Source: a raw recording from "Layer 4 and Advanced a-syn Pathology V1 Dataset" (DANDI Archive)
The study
Alpha-synuclein preformed fibrils, which seed Lewy-like aggregates, were injected into mouse primary visual cortex (V1), and neuronal calcium was later imaged there in vivo, in layer 4 at 3-6 months and in another mouse line at an advanced stage.

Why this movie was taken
It is one of many recordings collected to follow V1 activity after injection; it was not chosen for what it shows. Live Scnn1a-Cre:GCaMP8s mouse 1160, 3 months after injection; the file does not say whether it got fibrils or was a control. The run is labelled DG, read as drifting gratings; stimulus times are not stored. Two-photon imaging of GCaMP8s, targeted mainly to layer 4 excitatory neurons; it brightens when they fire and does not label aggregates. Left: fluorescence, fixed contrast. Right: same field, dF/F against each pixel's 30th percentile in this clip, 0% black to +68% white; falls below baseline are not shown, fine speckle is noise and embossed edges are motion. 150 frames, 0-59.6 s, each averaging 4 raw frames (10 Hz), an excerpt from 1500 raw frames. Frames were rigidly aligned (up to 5 px) and smoothed; bleaching was not corrected. Spatial scale not recorded; the picture may be rotated or mirrored.

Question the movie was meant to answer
How does calcium activity in V1 neurons vary across cells and over time during a visual stimulation run?

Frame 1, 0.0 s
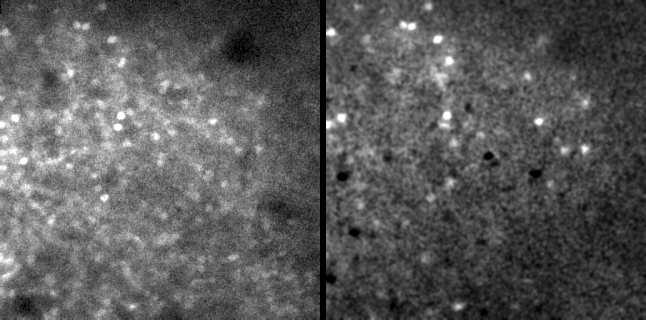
The movie shows a patch of mouse primary visual cortex in which mainly layer 4 excitatory neurons express GCaMP8s. From other work, these cells receive visual input from the thalamus and excite one another and the layers above. When they spike, calcium enters through voltage-gated channels and binds the sensor, so each soma brightens quickly and fades over a fraction of a second or longer. The diffuse glow between somata is neuropil, the mixed dendrites and axons. The dark unlabelled gaps are probably blood vessels, which lack the sensor and absorb light.

The run probes which neurons fire, when, and how much together, probably during drifting gratings. Aggregates are not visible, and whether this mouse received fibrils is unknown.

At the start a scattered minority of somata stand well above their own baselines, while the tissue between them is more modestly raised, by about 20% on average and most at upper left. In a central pair of neighbours, both somata are bright, but the upper is clearly more elevated over its baseline, so raw brightness alone, which also reflects expression and resting calcium, is a poor guide to firing. A few compact black spots sit at or below their low baseline level; if these are somata, they should be brighter for much of the coming minute.

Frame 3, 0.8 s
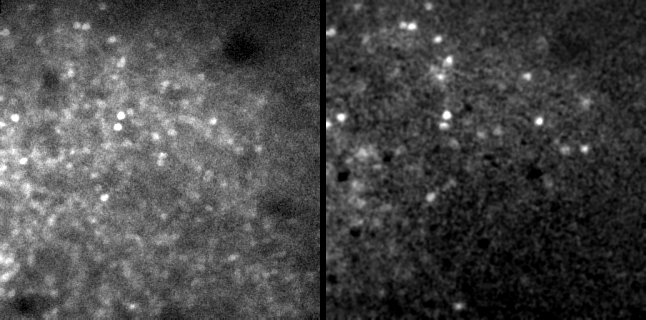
The local network is quieting in its shared background while a few neurons stay active. Neuropil falls toward baseline across much of the field, mostly within the first 0.4 s and most completely at lower right, yet a small patch at left rises slightly. Neuropil pools calcium from many dendrites and axons, so this probably reflects less common synaptic drive, perhaps after a stimulus or a change in arousal; a small focus shift could contribute.

Individual somata do not simply follow that decline. The upper cell of the central pair stays strongly elevated, probably through continued firing, since a single brief burst should have faded more with this sensor. A soma near the top dims steadily, consistent with calcium clearance after its spikes, while one below the pair brightens.

One black spot right of centre returns toward baseline as a compact soma brightens there, supporting the idea that it is a neuron that began in a quiet spell. Most of the others remain low.

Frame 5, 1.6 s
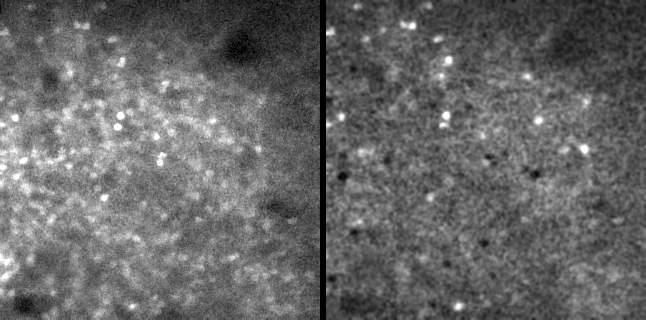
The network's shared activity rebounds: neuropil brightens in both 0.4 s steps across most of the field, most strongly in the lower right, where it had fallen furthest. The earlier lull was therefore brief. Many dendrites and axons probably regained calcium together as common input returned, from a visual stimulus or a change in arousal. The rise is two to three times larger in the lower right than in the upper left, which favours a regional signal from labelled processes over a uniform brightness change, though a focus shift could still contribute.

Individual neurons again diverge. A soma near the top keeps fading as the neuropil rises, consistent with calcium clearance outpacing any new spiking, while one at the left edge barely changes and so loses contrast with its surroundings. The soma below the central pair goes on brightening. The strongly active soma at right and another near the bottom brighten too, probably through further firing. Several black spots stay low and compact, so these sites, perhaps quiet somata, have not joined the rebound.

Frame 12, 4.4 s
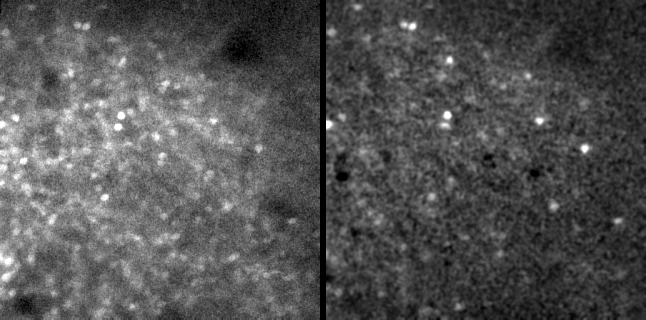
The network's shared activity crests and recedes again. Neuropil peaks near 2.0 s, then declines in uneven steps, with the steepest drop after 3.6 s and again deepest at lower right. Common input to these dendrites and axons has probably waned, though one rise and fall cannot be tied to a grating without stimulus times, and a focus shift could contribute.

As the background recedes, neurons take turns being active. A soma at the far right brightens by 2.0-2.4 s, one inward from it by 3.2 s, and a dimmer one below by 3.6 s; all three have begun fading by 4.4 s. Rising against falling neuropil, they were probably firing themselves, perhaps because of different stimulus preferences or spontaneous activity. The soma near the bottom fades over several seconds, so its firing has probably slowed or stopped.

The upper cell of the central pair and the strongly active soma at right stay elevated, suggesting sustained firing. Another right-hand soma dips and recovers by 4.0 s. Two prominent dark sites remain low.

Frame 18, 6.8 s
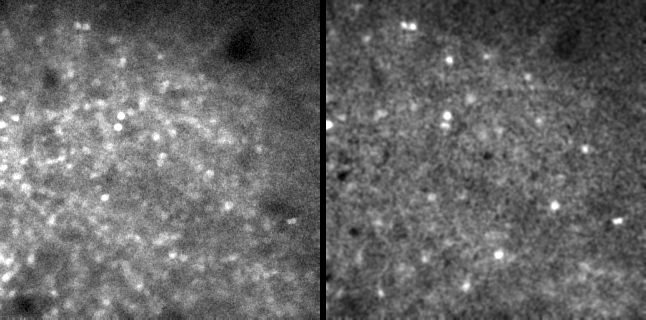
Layer 4 shared activity climbs again as a group of somata becomes active. Neuropil is lowest at 4.4-4.8 s, then recovers through 6.8 s, strongly at lower right, probably because common drive returned, though a focus shift could contribute.

The three right-hand neurons that took turns earlier all reactivate. The far-right soma is clearly brighter by 6.0 s, the one inward from it jumps by 6.4 s, and so does the lower one, now much brighter than before; another soma near the bottom joins them. These compact jumps exceed the neuropil rise, so the cells probably fired themselves. The three may share input or similar preferences, but two episodes without stimulus times cannot establish that.

Meanwhile the strongly active right-hand soma weakens and its upper neighbour fades steadily, consistent with slowing spiking. The right-hand dark site nears baseline by 6.8 s as its soma brightens, supporting a neuron leaving a quiet spell; two left-hand sites remain low.

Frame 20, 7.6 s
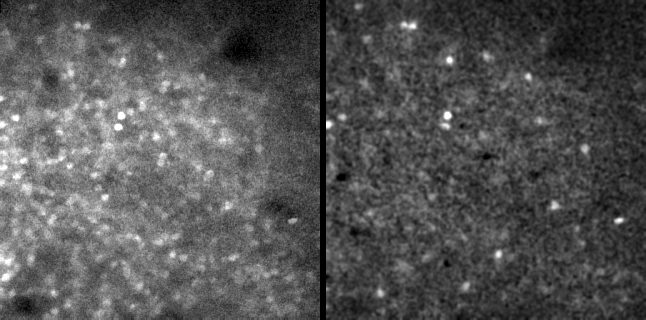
The shared activity that built up by 6.8 s collapses quickly: neuropil falls in both 0.4 s steps across almost the whole field, by about 7% on average and most at lower right. Common drive to labelled dendrites and axons has probably waned. The fall also reaches weakly labelled tissue, however, so a focus or light change could contribute.

The three reactivated right-hand neurons now separate. The far-right soma stays bright, the inward one fades sharply, and the lower one dims more moderately, so their episodes overlap without sharing one time course. The first probably keeps firing while spiking slows in the others and calcium clears. A soma toward the upper right brightens against the falling neuropil, probably from its own spikes.

The right-hand dark site dims again, but only about as much as the tissue around it, so a new quiet spell in that cell cannot be separated from the shared fall. Another compact site near the bottom drops toward its baseline more than its surroundings do, perhaps a neuron falling quiet.

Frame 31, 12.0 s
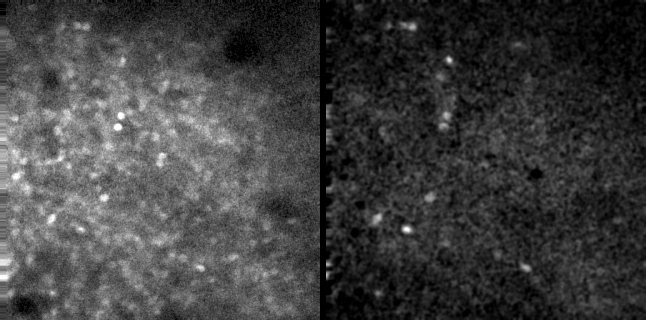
Layer 4 shared activity recovers first: neuropil rises from 7.6 s to about 9.2 s, then fluctuates, probably as common drive returns. The bottom dark site regains its usual level by 8.4 s, so its dip was brief. A left-hand soma brightens by 8.4-9.2 s, then fades, consistent with a short bout of firing. The far-right soma declines gradually through 11.2 s, so its spiking has probably slowed.

The abrupt change from 11.6 to 12.0 s is different and probably not simply neural silencing. The tissue, steady in overall brightness until 11.2 s, loses about 10% by 12.0 s, weakly labelled upper-right tissue included. The upper cell of the central pair, strongly elevated until then, and several other familiar somata weaken together. New ones stand out toward the lower right by 11.6 s and the lower left by 12.0 s. The smeared left edge, present from 11.2 s, shows that the brain shifted, probably as the mouse moved, and a depth change may have exchanged the cells in focus. The new somata may also be firing, but these frames cannot separate the two.

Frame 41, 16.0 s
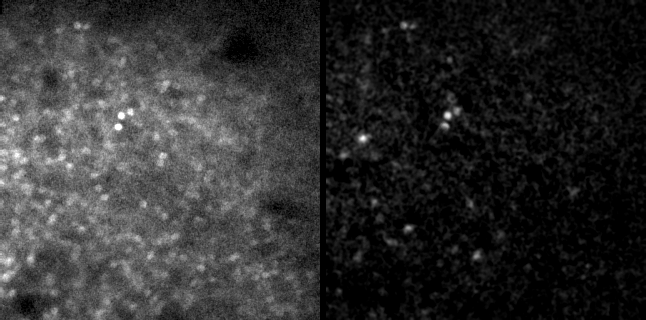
Layer 4 passes through a modest, uneven shared rise and then a sharp quieting. Neuropil brightens by 13.2 s, dips, peaks near 14.4 s and falls to near baseline across almost the whole field by 16.0 s. Common drive to these dendrites and axons has probably dropped, though the tissue is still displaced for much of this time and a focus shift could contribute.

Within that window, neurons recruit one after another. A lower-left soma jumps at 13.2 s and fades over the next two seconds or so. The upper cell of the central pair strengthens at the same time and stays high, so it has probably resumed firing, unless it has partly returned to focus. A third neighbour peaks at 13.6 s, then fades. Two somata below centre jump by 14.4 s, peak by 14.8 s and have lost more than half their elevation by 16.0 s, consistent with bursts and calcium clearance; one co-activation cannot show shared input. A left-hand soma jumps at 14.4 s as well and outlasts them, staying bright at 16.0 s.

The edge smear, strongest at 12.0-12.4 s, has nearly cleared by 16.0 s, yet the far-right somata have not returned. They may truly be quiet, or a depth change may persist.

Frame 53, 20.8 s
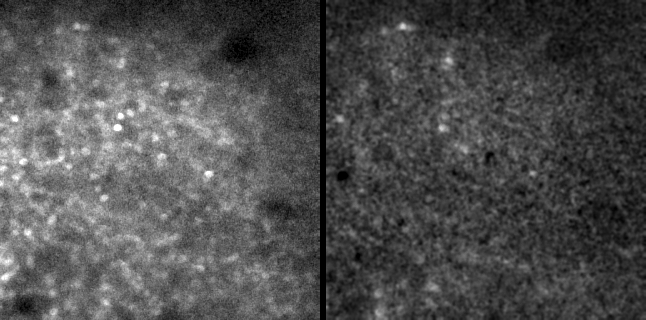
Layer 4 passes through a deep lull and then a broad recovery. Neuropil is lowest at 16.4-17.6 s, jumps partway back at 18.0 s, dips again at 20.0-20.4 s, then jumps across nearly the whole field by 20.8 s. Common drive has probably returned, but the weakly labelled upper-right tissue rises too, so light or a drifting imaging plane may contribute.

Individual somata follow their own courses. The upper cell of the central pair dims slowly while the lower persists and becomes the more elevated of the two by about 18 s; the third neighbour and the left-hand soma fade, consistent with slowing spiking. A soma below and right of the pair rises by 19.6 s and remains elevated at 20.8 s, so it probably keeps firing for at least a second.

A right-hand site that was dark at 18.4-19.2 s becomes a bright soma by 19.6-20.0 s, yet reads only slightly above baseline. Its baseline must therefore be high, which supports dark sites being somata that are usually brighter. Renewed firing or a return into focus could explain its reappearance.

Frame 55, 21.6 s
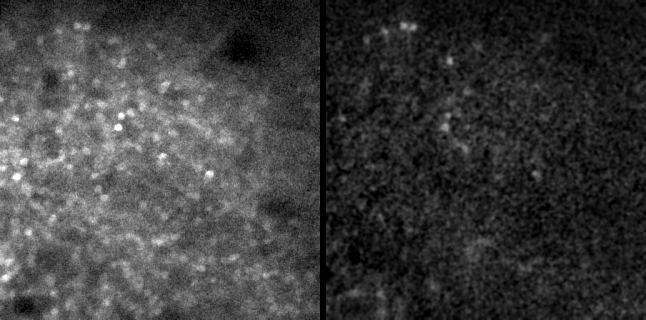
Layer 4 loses its shared rise within 0.4 s: neuropil falls across nearly the whole field by 21.2 s and then changes little by 21.6 s, so the broad recovery at 20.8 s was brief. Common drive has probably dropped, but the weakly labelled upper-right tissue falls too, so a focus or light change remains possible.

Against that decline, the dark left-hand site becomes a bright soma: black at 20.8 s, it nears its own baseline by 21.2 s and blends in by 21.6 s as its raw fluorescence climbs. This is probably a usually active neuron resuming firing, further support for dark sites being quiet somata. The site right of centre also returns toward baseline, although a slight lateral shift may contribute there.

Near the top, a second soma joins its elevated neighbour by 21.2 s and both persist, consistent with firing in both. The central pair's lower cell stays elevated, while the left-hand soma above the former dark site fades after 21.2 s, probably as calcium clears.

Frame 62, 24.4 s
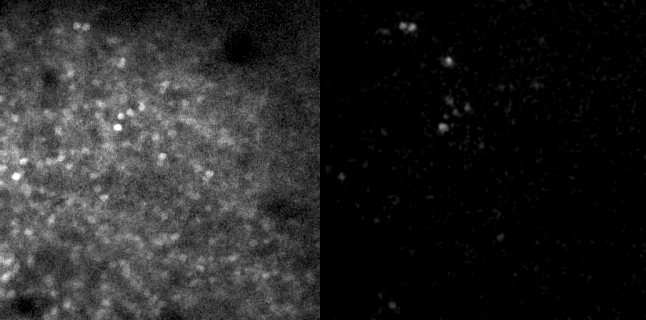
Layer 4 passes through another brief shared rise: neuropil brightens across much of the field at 22.0-22.4 s and falls back by 22.8 s, probably as common drive returns and wanes.

Several neurons outlast it. The central pair's lower cell, the two neighbouring somata near the top and the soma below them stay elevated, suggesting continued firing. A neighbour above and right of the pair brightens at 22.4 s, dims by 22.8-23.2 s and brightens again by 23.6 s, consistent with two short bouts. The neuron at the former dark left-hand site now rises above its baseline and stands out by 23.2 s, so it has probably resumed firing, while a bright right-hand soma fades after 22.0 s.

The plunge at 24.4 s is probably not mainly neural. Almost the whole field, weakly labelled tissue included, loses about 12% within 0.4 s, in nearly the same proportion everywhere, yet familiar somata stay sharp and in place. A fall in illumination or signal collection fits better than neurons falling silent together or the cell exchange suspected at 12.0 s, though reduced drive or a small focus shift could contribute.

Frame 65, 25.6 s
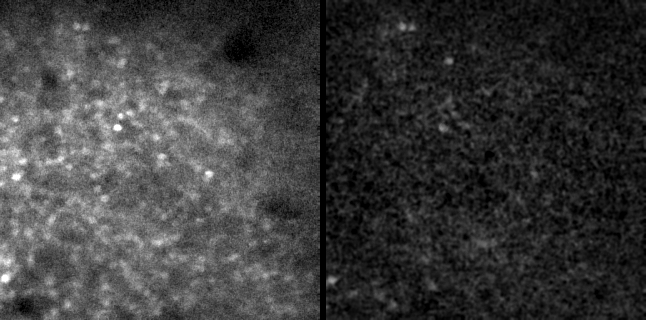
Layer 4's background returns to slightly above baseline, while several active neurons fail to rise with it. The field is still dark at 24.8 s and recovers mainly over the next 0.8 s, with faint patches leading in the lower half by 25.2 s. Those patches suggest some returning neuropil activity. By 25.6 s, though, the weakly labelled upper-right tissue has risen about as much as the rest, so a change in light or focus probably still contributes.

The two neighbouring somata near the top, the soma below them and the central pair's lower cell hold at roughly 30% above baseline while the tissue around them rises, so their lead over their surroundings shrinks. If light or focus lifted the whole field, their own calcium has probably fallen as firing slowed. A soma at the lower left edge brightens by 25.2 s and persists, consistent with new spiking. A right-hand soma becomes brighter in raw fluorescence by 25.6 s yet reads only modestly above its own baseline, so it has probably resumed its usual activity rather than fired unusually strongly.

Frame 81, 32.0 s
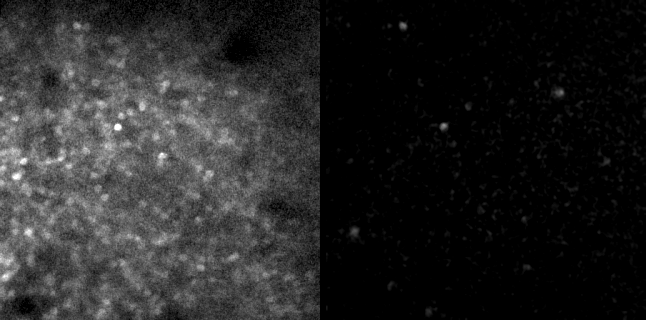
Layer 4 settles into sparse, staggered firing over a modest background, then almost the whole field drops below baseline by 32.0 s. The background is highest at 26.0 s and 27.2-27.6 s, nearly reaches baseline at 29.2-29.6 s and partly recovers by 30.0-31.2 s. These small swings may reflect changing common drive, with light or focus contributing.

The right-hand soma that had just resumed activity peaks at 26.4 s and then declines, dimming below its own baseline by 32.0 s, consistent with a bout of firing and calcium clearance. The central pair's lower cell and the left of the two top somata stay elevated, suggesting continued firing. A neighbour below and right of the pair emerges by 28.0-28.8 s, strengthens by 30.8 s and is nearly gone by 32.0 s.

The final drop resembles 24.4 s: familiar somata remain sharp and in place, so less light or a small focus shift probably contributes alongside any loss of drive. A soma toward the upper right jumps at 31.2 s, peaks at 31.6 s and is already fading at 32.0 s, probably a short burst. One at lower left, weakly raised since 30.8 s, stands out at 32.0 s mainly because its surroundings fall away. A depth change could contribute to either.

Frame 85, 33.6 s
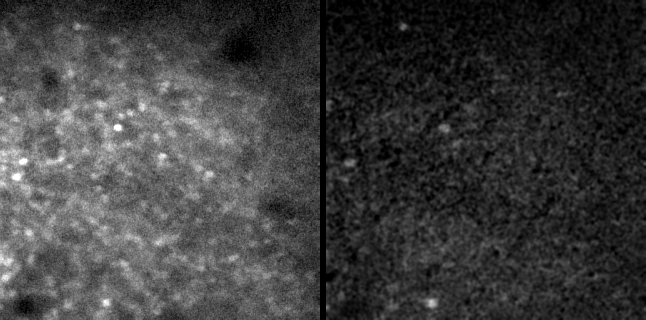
Layer 4's background sinks further by 32.4 s, jumps back by 32.8 s, dips slightly, then rises again by 33.6 s, most strongly in the lower half. Weakly labelled tissue also rebounds at 32.8 s, so light or focus probably contributes to that first jump. The uneven later rise suggests some calcium returning to dendrites and axons, although small somata look hazier at 33.6 s and a depth shift remains possible.

A soma near the bottom jumps well above its surroundings by 32.8 s, stays bright at 33.2 s and begins fading by 33.6 s, consistent with a burst and calcium clearance. A left-edge soma emerges by 32.8-33.2 s and strengthens by 33.6 s, probably through its own firing. The upper-right soma that stood out at 32.0 s has largely faded by 32.4 s and returns only weakly with the field, while the lower-left one fades by 33.2 s; they either fired briefly or passed through focus. The central pair's lower cell dips and recovers with the field, staying about as elevated as before, so its active state continues.

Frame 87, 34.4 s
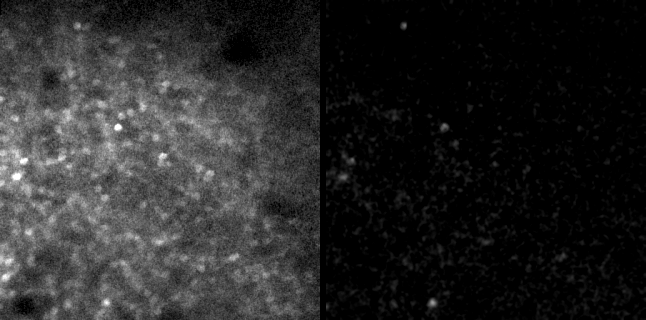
Layer 4 loses the shared rise of 33.6 s in two steps, the second leaving almost the whole field below baseline by 34.4 s. The lower-half glow disappears, so common drive to the labelled dendrites and axons may have waned. The weakly labelled upper-right tissue falls just as completely, however, and small somata look crisper than in the hazy frame at 33.6 s. A depth or light change therefore probably accounts for much of this drop, and perhaps for part of the preceding rise.

A few neurons stand out against the fall. The top soma and the central pair's lower cell stay above baseline, consistent with continued firing. The bottom soma stays high at 34.0 s and dims only modestly by 34.4 s, so some further spiking may have slowed its decay. The left-edge soma dims by about a third at 34.0 s but then holds as the field keeps falling. Its lower neighbour, the former dark left-hand site, stays just as elevated, so both probably keep some activity.

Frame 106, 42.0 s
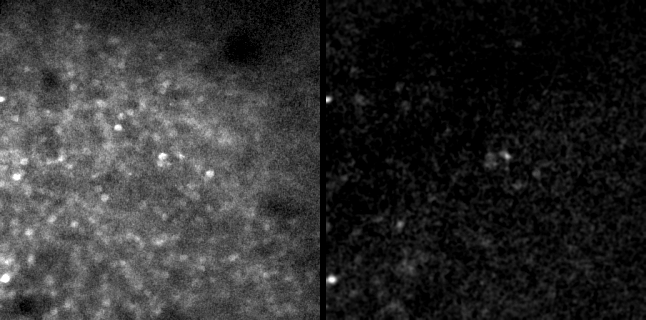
Layer 4 activity continues in small, changing sets of neurons while its background slowly builds and then breaks. The bottom soma fades out by 36.4 s, apart from a weak return near 39.6 s, and the top one, briefly stronger at 36.8 s, fades by 39.6-40.4 s, so their firing has probably slowed. A lower-left soma jumps at 35.6 s and is much weaker by 36.4 s, consistent with a short burst. Two others nearby are bright together at 39.6 s. The first to peak is nearly gone by 40.8 s, while its neighbour peaks at 40.0 s and outlasts it, so they share timing only loosely.

Neuropil is highest at 39.2-40.0 s. Nearly the whole field then falls by about 12% in one step, below baseline from 40.4 s, with somata still in place, closely resembling the proportional drop at 24.4 s; light or focus probably contributes. By 41.6-42.0 s the background has returned mainly in the lower half, which hints at regional calcium recovery.

Two left-edge somata are then strongly elevated, the upper already bright at 39.6 s, probably through renewed firing. A soma right of centre joins them at 42.0 s more weakly, while the central pair's lower cell, still slightly elevated at 40.8 s, has returned to baseline, ending its long active spell at least for now.

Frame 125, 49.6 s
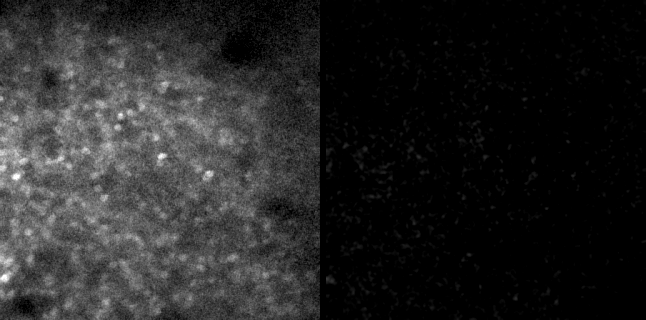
Layer 4 activity shifts to a different set of neurons and then falls into its quietest spell so far, with no soma clearly elevated by 49.6 s. The upper left-edge soma fades after 43.6 s, though sideways motion from 44.0 s makes it hard to follow. The lower one weakens more slowly, consistent with slowing spiking. An upper-left soma emerges as they fade and stays modestly elevated through 47.2 s.

Two neurons right of centre, at sites that were black when the movie began, now dominate. The nearer one is elevated from 43.6 s and strongest at 44.8 s. The farther one jumps at 45.6 s, while the tissue around them is near or below baseline, so they probably fired themselves. Both dim over 46.4-48.0 s as calcium clears; one overlapping episode cannot establish common input. The central pair stays quiet, and its lower cell, active for so long, loses raw brightness until it lies well below its own baseline, by roughly 20% or more. Its firing has probably largely stopped, although a focus change could add to this.

Neuropil elevation shifts from the lower half at 43.2 s to the upper left at 45.6 s, perhaps reflecting changing regional drive or a tilting focal plane. Nearly the whole field is below baseline at 46.4 s and again at 48.0-49.2 s, weakly labelled tissue included, with somata in place, so light or focus probably adds to real quieting. Only a faint recovery follows.

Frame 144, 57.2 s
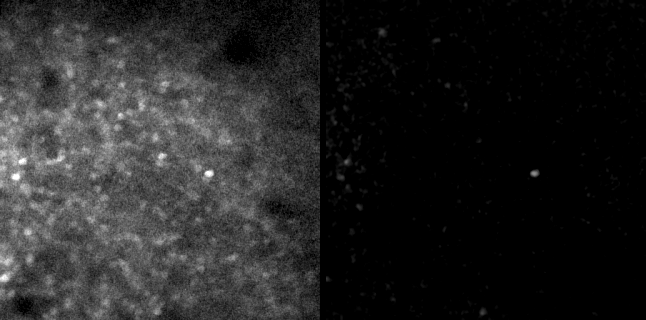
Layer 4 leaves its quiet spell mainly through individual neurons, with only brief, weak rises in the background. The farther of the two somata right of centre that were bright at 45.6 s rises modestly at 50.4-51.6 s and is near baseline by 53.2-53.6 s. It is then strongly elevated from 54.0 s through 57.2 s, consistent with a weak bout followed by more sustained firing.

Others are briefer: a soma at the bottom edge flares at 50.4 s and fades within about a second. A lower-left soma flares at 51.6-52.0 s and decays over the next two seconds. One near the top jumps at 54.0 s and fades over the next two seconds or so, longer than a single brief burst would be expected to last with this sensor, so spiking may have tapered off. Their different times suggest separate drive or stimulus preference, which missing stimulus times leave untested.

The background flickers up at 50.4 s and 54.0 s, the latter most clearly at upper left, and falls back within 0.4 s each time. Weakly labelled tissue takes part, so light or focus probably contributes. By 57.2 s a left-edge soma brightens amid a weak local neuropil rise, perhaps as regional drive returns.

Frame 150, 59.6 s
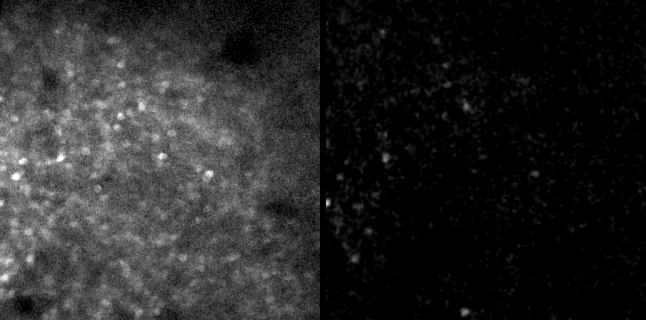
Layer 4 ends the clip as it has mostly behaved: single neurons become active at different times over a weak background. The soma right of centre keeps its strong elevation through 57.6 s, then fades mainly by 58.4 s to a faint remainder, consistent with slowing spiking and calcium clearance.

Two neighbouring somata at the bottom edge are bright together by 57.6 s. The right one, faintly visible at 57.2 s, fades by 58.8 s, while the left stays elevated to the end, probably through further firing. An upper-central soma emerges by 58.0 s and persists as the background falls, so it probably fired too. A left-hand soma stands out by 59.6 s; a spot at the left edge is less certain because motion could create it.

The background rises to 58.0 s and then recedes unevenly. Weakly labelled tissue joins in, so light or focus probably contributes alongside shared drive.

Across the minute, somatic activity is sparse and staggered, but tuning and any fibril effect remain untested.

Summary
Layer 4 excitatory neurons in V1 receive thalamic input and excite one another and the layers above. Their spikes admit calcium, which GCaMP8s reports in somata and in the surrounding neuropil. Here a small, changing minority of somata was active over a fluctuating shared background. In layer 2/3 of V1, other work also finds neuropil fluctuations that are far more coherent across the tissue than those of single cells [PMC5519560].

Neuropil fell by 0.8 s, peaked near 2.0 s, rose again to 6.8 s and collapsed by 7.6 s, with strong swings at lower right. Three right-hand neurons took turns at 2.0-3.6 s and reactivated by 6.4 s. From 11.2 s the brain shifted, and by 12.0 s the visible active set had changed. Broad swings followed, including a rise at 20.8 s that was lost by 21.2 s. The central pair's lower cell stayed elevated until about 40 s, then sank well below its baseline, while others fired briefly.

Near-total drops at 24.4, 32.0, 34.4, 40.4 and 46.4-49.2 s probably include light or focus changes; those at 24.4 and 40.4 s took about 12% from all tissue in nearly the same proportion. The last ten seconds held a few staggered episodes, with a soma right of centre strongest at 54.0-57.6 s.

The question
The movie answers this partly. Activity clearly varies across cells: at 0.0 s scattered somata are strongly elevated over a modestly raised background, and by 7.6 s a partly different set stands out. It also varies within cells, from bursts of a few seconds (bottom soma, 32.8-36.0 s) to elevation lasting many seconds (the central pair). At 34.4 s only a few somata rise above a background below baseline, and at 59.6 s another sparse set does.

The general decline in dF/F is not reliable evidence of falling activity. Overall brightness showed no net loss up to 11.2 s, and much of the loss came by 17 s, around the brain shift, which suits a focus change better than steady bleaching. Three other recordings from this dataset show no such decline. They do show abrupt whole-field falls of 10-12%, one of them a spontaneous run, so such falls are not evidence of a grating response. Without stimulus times, visual responses and tuning cannot be tested; without treatment status or a comparison group, neither can a fibril effect.

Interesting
1. Several somata switch state for long periods. Sites black at 0.0 s, including those at left and right of centre, are bright somata in raw fluorescence by 21.6 s and again at 59.6 s, and the two right of centre are the brightest cells over their baselines at 45.6 s. This could be turnover of the active ensemble. I am fairly confident they are neurons, but less so about turnover, since focus may have changed at 12.0 s. Volumetric imaging with a calcium-insensitive red marker would separate the two.

2. The central pair fades in turn. The upper cell is far above its baseline until about 11 s and reaches baseline by about 32 s without returning; the lower outlasts it, reaching baseline at 42 s and lying 20% or more below it for most of the time from about 45 s. GCaMP8s fades within a fraction of a second after spikes [PMC10060165], so such slow courses need sustained firing, a changing resting calcium level or a drift in focus. The order is clear; its cause is a guess. Electrical recording from such cells with the depth tracked could test it.

3. Three right-hand neurons were active close together twice, at 2.0-4.4 s and 6.0-6.8 s, perhaps through shared input. Confidence is low. Correlations across many trials, tested against shuffled timing and corrected for neuropil, would help.

